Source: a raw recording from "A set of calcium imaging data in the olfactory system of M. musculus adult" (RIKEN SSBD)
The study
In vivo two-photon GCaMP imaging of the adult mouse olfactory system, from sensory neurons to mitral/tufted cells. The collection was made to compare activity during nasal airflow (natural breathing, artificial sniffing or continuous flow) and during odors at several dilutions.

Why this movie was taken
It is one odor trial of many. A living, tracheotomized mouse expresses GCaMP3 (brighter when calcium rises) in mitral/tufted cells of the olfactory bulb; the signal is inferred to come from dendrites in glomeruli. Odor: butyric acid 1:100 (inferred from the label) for 12 s; artificial sniffing, one cycle per 0.6 s (inferred). Odor onset is not recorded; about 55 s is inferred from sampled trials of the series. Both panels show one 505 x 24 µm strip, 0.66 µm per displayed pixel. Top: fluorescence. Bottom: dF/F against the 48-53 s mean (black no change; red, yellow, white increasing; blue, cyan decreasing), blurred 4 µm. Frames are 0.111 s apart, each the mean of 3 scans, covering 48.0-75.9 s of an 81 s recording. Motion and bleaching are uncorrected.

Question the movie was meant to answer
Does fluorescence change around the odor period, and if so where, when and in what direction?

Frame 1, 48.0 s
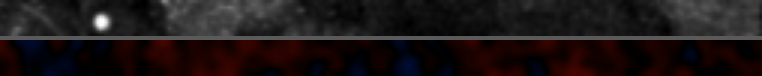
Mitral and tufted cells, the output neurons of the olfactory bulb, are at rest here before the inferred odor onset near 55 s. Each typically sends a primary dendrite into one glomerulus, where axons of sensory neurons sharing one odorant receptor converge and release glutamate. Excitation lets calcium into the dendritic tuft through NMDA receptors and voltage-gated channels, brightening GCaMP3, while local interneurons restrain it. Tracheotomy separates nasal airflow from breathing, so the artificial sniff sets odor delivery; in other work airflow alone also drives some sensory neurons.

The strip crosses two brighter, finely textured patches, one roughly 90 µm across and one cut off by the field's end, which are probably glomeruli packed with labelled tufts. The dimmer stretch between them could hold weakly labelled glomeruli or the tissue separating them. A very bright, round body about 9 µm wide at half its brightness is probably a soma, or a slice through one, perhaps of an external tufted cell, though its brightness may reflect heavy expression rather than activity.

Calcium is near its baseline mean: dF/F is faint, mixed in sign and only slightly positive over the first patch, within what noise, motion or sniff phase could produce. Butyric acid will test which glomeruli are excited, suppressed or left unchanged.

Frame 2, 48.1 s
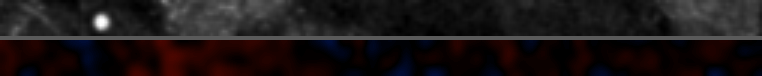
The mitral and tufted cells are still at rest, with no clear calcium event over this tenth of a second. Across the dim stretch between the two probable glomeruli, the faint positive and negative spots rearrange from one frame to the next. GCaMP3 usually takes hundreds of milliseconds to dim after calcium falls, so this rapid reshuffling is more likely noise than dendrites switching on and off.

The first glomerulus differs slightly: its weak positive dF/F persists and looks a little stronger toward the side facing the bright soma. Tufts sharing receptor input could hold such a signal together, perhaps through spontaneous or airflow-driven glutamate release, but a small tissue shift along that bright edge could do the same. The interval spans only about a fifth of the inferred 0.6 s sniff cycle, so two frames cannot show whether the signal follows airflow. The soma shows no obvious brightening.

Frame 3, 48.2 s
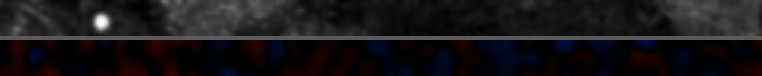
The mitral and tufted cells remain at rest, and the first glomerulus's weak shared signal has already gone. Its dF/F, about 5% above the mean and strongest toward the soma a frame ago, has broken into traces near zero, while the dim stretch beyond it leans slightly negative. GCaMP3 can follow so small a fall: in beating heart cells its fluorescence drops within about 0.2 s [PMC4630588]. The tufts may therefore be clearing calcium after a small airflow-driven pulse of glutamate, although noise could look the same in a single step.

The drop extends beyond one glomerulus, so slight brain motion or a fluctuation in detected light could contribute, but the soma neither shifts visibly nor changes clearly. A sniff-linked calcium rhythm should recur about every 0.6 s, and this interval is too short to test that.

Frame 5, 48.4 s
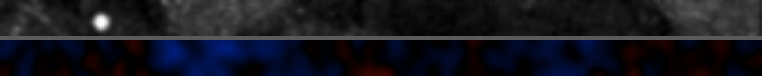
The first glomerulus's mitral and tufted tufts now share a small dip below their baseline mean. Weak negative dF/F fills most of that patch and has held for two successive frames, while the second glomerulus stays mixed and the soma shows no obvious change. This coherence makes pure noise less likely, and the contrast with the second glomerulus weakens a field-wide loss of detected light as the sole cause.

Slightly positive, then near zero, then negative over about 0.4 s, this glomerulus could be showing the falling half of a 0.6 s sniff rhythm. If so, airflow-driven glutamate release is probably waning between sniffs and tuft calcium is clearing, perhaps helped by periglomerular inhibition. Negative dF/F would then mark a trough around the mean, not necessarily active suppression. Breathing-related tissue movement remains possible. A sniff-linked rhythm predicts a rebound near 48.6-48.7 s.

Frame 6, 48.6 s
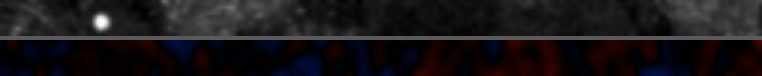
The first glomerulus's mitral and tufted tufts have recovered from their shared dip: its broad negative dF/F has given way to weak, mixed values near zero. That is roughly when a 0.6 s sniff rhythm predicted a rebound. If airflow drives it, sensory axons are probably releasing glutamate again and calcium is re-entering the tufts, a rise that GCaMP3 can report faster than a fall.

The evidence is still thin, because the glomerulus has returned only to its mean and not above it. The dim stretch beyond it, which had leaned negative, now leans slightly positive, so part of the change is not specific to one glomerulus. The glomerulus's fine texture also looks a little crisper, so a small focus shift from brain motion could contribute. A positive phase in the next frame or two, then another dip near 48.9-49.0 s, would favour sniff-locked input. The soma shows no obvious change.

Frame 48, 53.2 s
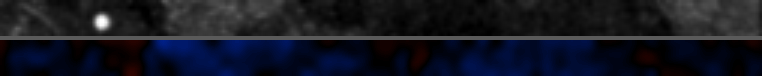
The mitral and tufted cells are still in their pre-odor state, but the first glomerulus's tufts clearly follow a rhythm. Their dF/F has swung above and below the mean about every 0.60 s through this interval, matching the inferred sniff: negative at 52.6 s, positive at 52.9 s and negative again now. Airflow-driven sensory axons probably release a pulse of glutamate each cycle, and calcium then partly clears. Even without odor, principal neurons in other mice lock to the sniff, at least partly through mechanosensation in sensory neurons [PMC7378796]. Two cycles, near 50.5 and 51.1 s, rose to 11-13%, about twice the usual crest, so the tufts also had a brief spontaneous burst, or a couple of stronger airflow responses.

The part of the dim stretch nearer the end glomerulus swings at the same period about half as strongly, roughly 0.05 s earlier, while the tissue between these two rhythmic patches barely does. This patchwork suggests a second, weakly labelled sniff-paced glomerulus. Sideways sniff-linked movement is only about 0.1 µm or less, although movement through focus is not excluded. The present trough is a phase of that cycle, not inhibition by odor; an odor response should outlast it.

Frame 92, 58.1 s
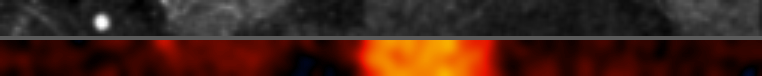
Butyric acid has most likely switched on two glomeruli within the same sniff. One had been hidden in the dim stretch: from about 55.6 s its mitral and tufted tufts brighten together across about 80-85 µm with sharp borders, as expected if receptor-matched sensory axons release glutamate there. Sparse labelling or low resting calcium had probably concealed it. The first glomerulus, which had sunk slightly below its mean around 54 s, follows about 0.1 s later and jumps to about 40% dF/F at 56.0 s, three times any earlier crest. Odor therefore drives both.

Their courses then diverge. The hidden glomerulus grows over three sniffs, cresting near 30, 62 and then 72%, and its troughs soon stay far above baseline, probably because each glutamate pulse lands on calcium not yet cleared. The first glomerulus is strongest on its first odor sniff and slips toward 31% by 57.9 s, which suggests early adaptation or growing local inhibition.

The first glomerulus also crests 0.1-0.2 s after the hidden one in each sniff, so brain motion alone is unlikely. The tissue toward the end glomerulus gains about 7%, and the end glomerulus 5-8%, weak signals that could be local drive or out-of-focus light. No suppression appears.

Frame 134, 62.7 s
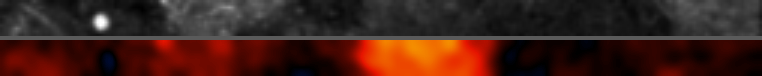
The hidden glomerulus's mitral and tufted cells are still driven at full strength about 5 s later, so the response is sustained rather than a burst at odor onset. Calcium in their tufts rises from a trough at 62.2 s to a peak at 62.4-62.5 s, then falls by 62.7 s without approaching baseline. This fits the inferred 0.6 s sniff: each cycle probably brings fresh glutamate onto residual calcium. Its crests stayed at 70-77% through the interval, so these tufts show no adaptation.

The first glomerulus does adapt. Its crests have fallen from about 32% to around 18-24%, and its troughs from about 11% to 2-5%, so the part of its signal that outlasts each sniff is shrinking. Sensory-neuron adaptation or local inhibition could cause this; in awake mice, excitatory mitral and tufted responses also shrink with repeated sniffs of an odor [PMC4672005]. It still crests about 0.15 s after the hidden glomerulus, at 62.6 s against 62.4-62.5 s here.

A small negative spot beside the soma is probably not suppression, because the soma has shifted roughly 0.5 µm away from that side. The end glomerulus keeps only about 4% above baseline.

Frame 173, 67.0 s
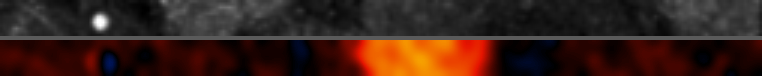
The hidden glomerulus's mitral and tufted tufts are still strongly driven near the inferred odor end at about 67 s. Their calcium peaks at 66.6 s, falls to a trough at 66.9 s and is turning up again now. Their crests have eased only from about 79% at 63.1 s to 70%, so adaptation or bleaching is slight. Sensory axons are probably still releasing glutamate each sniff, although slow calcium clearance and GCaMP3 help keep the troughs high.

The first glomerulus is near baseline at 66.5 s, peaks around 66.8 s and is nearly back now, again lagging. Its crests are now about 16%, though one near 64.4 s still reached 27%, so its odor drive has faded unevenly toward its airflow ripple.

A faint negative patch beside the hidden glomerulus, toward the end glomerulus, appears only at sniff troughs. Averaged over a cycle that tissue is still 3-4% above baseline, so this is a rhythm riding on a waning positive signal rather than sustained lateral inhibition. The spot beside the soma now has a positive partner on the opposite side, reinforcing displacement rather than suppression. The end glomerulus keeps its weak elevation, about 3%.

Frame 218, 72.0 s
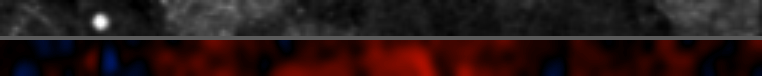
The hidden glomerulus's mitral and tufted tufts have lost most of their calcium signal. Their last full sniff pulse peaked near 67.3 s, the next never came, and dF/F fell from about 68% to 18-19% by 68.1 s. Sensory axons have probably stopped delivering strong glutamate pulses, letting pumps and exchangers lower tuft calcium. A weak signal, strongest in a narrow band within the glomerulus, then declines slowly from about 18% to 12% with almost no sniff pulses. That is too slow for GCaMP3 decay, so lingering odor or lasting activity in some tufts is more likely.

Odor removal also sets off responses elsewhere. The first glomerulus, worn down by the end of the odor, rebounds to about 25% at 67.9 s and 20% at 68.6 s before returning to its airflow ripple. The tissue beyond the soma, crossed by a thin neurite, brightens to about 13% near 68 s and is back at baseline by 70 s, an off-response. The tissue between the hidden and end glomeruli dips about 3% below baseline from 67.6 to 69 s, probably brief suppression or lost airflow drive. Off-responses are a known minority among juxtaglomerular cells and glomeruli [PMC3578271]. The soma does not jump sideways then, which argues against movement.

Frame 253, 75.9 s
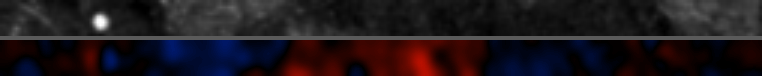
The mitral and tufted cells have largely returned to their pre-odor state, about 9 s after the inferred odor end. The hidden glomerulus keeps a weak positive signal, strongest in a narrow band within it, that has faded only from about 12% to 10% since 72.0 s and scarcely follows the sniff cycle. Slow GCaMP3 decay cannot explain this. A few tufts may stay active, or traces of butyric acid may linger. The paired signals across the soma show tissue still displaced by about 0.6 µm, but so small a sideways shift should do little in this smooth, dim tissue; a change of focus remains possible.

The first glomerulus has resumed its airflow ripple: slightly negative at 75.5 s, positive at 75.6 s and broadly negative now. The rhythmic tissue toward the end glomerulus swings at the same period and crests about 0.1 s earlier, as expected if both follow airflow with different delays, and its negative phases need no lateral inhibition.

Overall, two glomeruli responded to the odor: the hidden one strongly and steadily, and the first one briskly at onset, then adapting. The end glomerulus changed only weakly, and the soma showed no clear response of its own.

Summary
Mitral and tufted cells carry odor signals out of the olfactory bulb. Their dendritic tufts gather glutamate from receptor-matched sensory axons within a glomerulus, and GCaMP3 reports the resulting calcium. From 48 to about 55.5 s, the first glomerulus and a dim patch near the end glomerulus rippled every 0.60 s, while tissue between them barely did, so airflow probably drives them separately.

Butyric acid then most likely excited two glomeruli in one sniff. The hidden glomerulus rose at about 55.6 s and climbed over three sniffs, cresting near 30, 62 and 72%. It gave 20 pulses, about 12 s in all, with crests near 70-79% and little adaptation. The first glomerulus followed about 0.1 s later, reached 41% on its first odor sniff, then adapted to about 16% by 67 s.

After the last full pulse at 67.3 s, the hidden glomerulus fell to about 18% within a second and then faded slowly to 10%. As it fell, the first glomerulus rebounded to 25%, tissue beyond the soma gave a brief off-response, and tissue beside the hidden glomerulus dipped below baseline until about 69 s.

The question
Largely answered. Fluorescence clearly changes around the inferred odor period. One glomerulus, about 80-85 µm across and nearly invisible at rest, is strongly excited from about 55.6 to 67.5 s. A second is strongly excited at onset, then adapts and rebounds at offset. The end glomerulus and its neighbouring tissue rise weakly, by up to 5-11% falling to 3-4%, which could be local drive or out-of-focus light. The soma shows no clear response of its own. A small dip after offset is the only candidate suppression. Three other trials with the same odor show the two main responses, the first glomerulus's rebound and the off-response, and two of them show the dip below baseline. Because odor onset is inferred and there is no blank-air trial, neither true latency nor specificity for butyric acid can be established. dF/F is understated because detector offset was not removed, so amplitudes should not be compared closely between dim and bright tissue.

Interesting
1. The first glomerulus peaks about 0.15 s after the hidden one, with sniff-by-sniff lags of 0.10-0.19 s and averages of 0.16-0.17 s in the other trials. Receptor affinity, airflow sensitivity or inhibition could set this phase. Confidence in the lag is high, in its cause low. Varied sniff rates, blank air and imaging of sensory-axon input would test it.

2. The two glomeruli adapt differently under one stimulus: the first is strongest on its first sniff, the hidden one on later sniffs. A change in odor delivery common to both cannot by itself explain this. Receptor adaptation in one set of axons, or inhibition recruited by the other glomerulus, could. Imaging axon terminals, and blocking GABA receptors, would separate these.

3. Odor removal triggers responses: rebound in one glomerulus, an off-response beyond the soma and a dip beside the hidden glomerulus. Release from inhibition during odor is an attractive but unproven cause. Off-responses are known in juxtaglomerular cells and glomeruli [PMC3578271]. Varying odor duration would show whether they follow offset.

4. A weak signal persists in a narrow band of the hidden glomerulus to 75.9 s, in the same place in the other trials. It is too slow for GCaMP3 and random drift is unlikely, so lasting tuft activity or lingering odor is probable; a focus change repeated in each trial is not excluded. Longer recordings with a calcium-insensitive marker would decide.

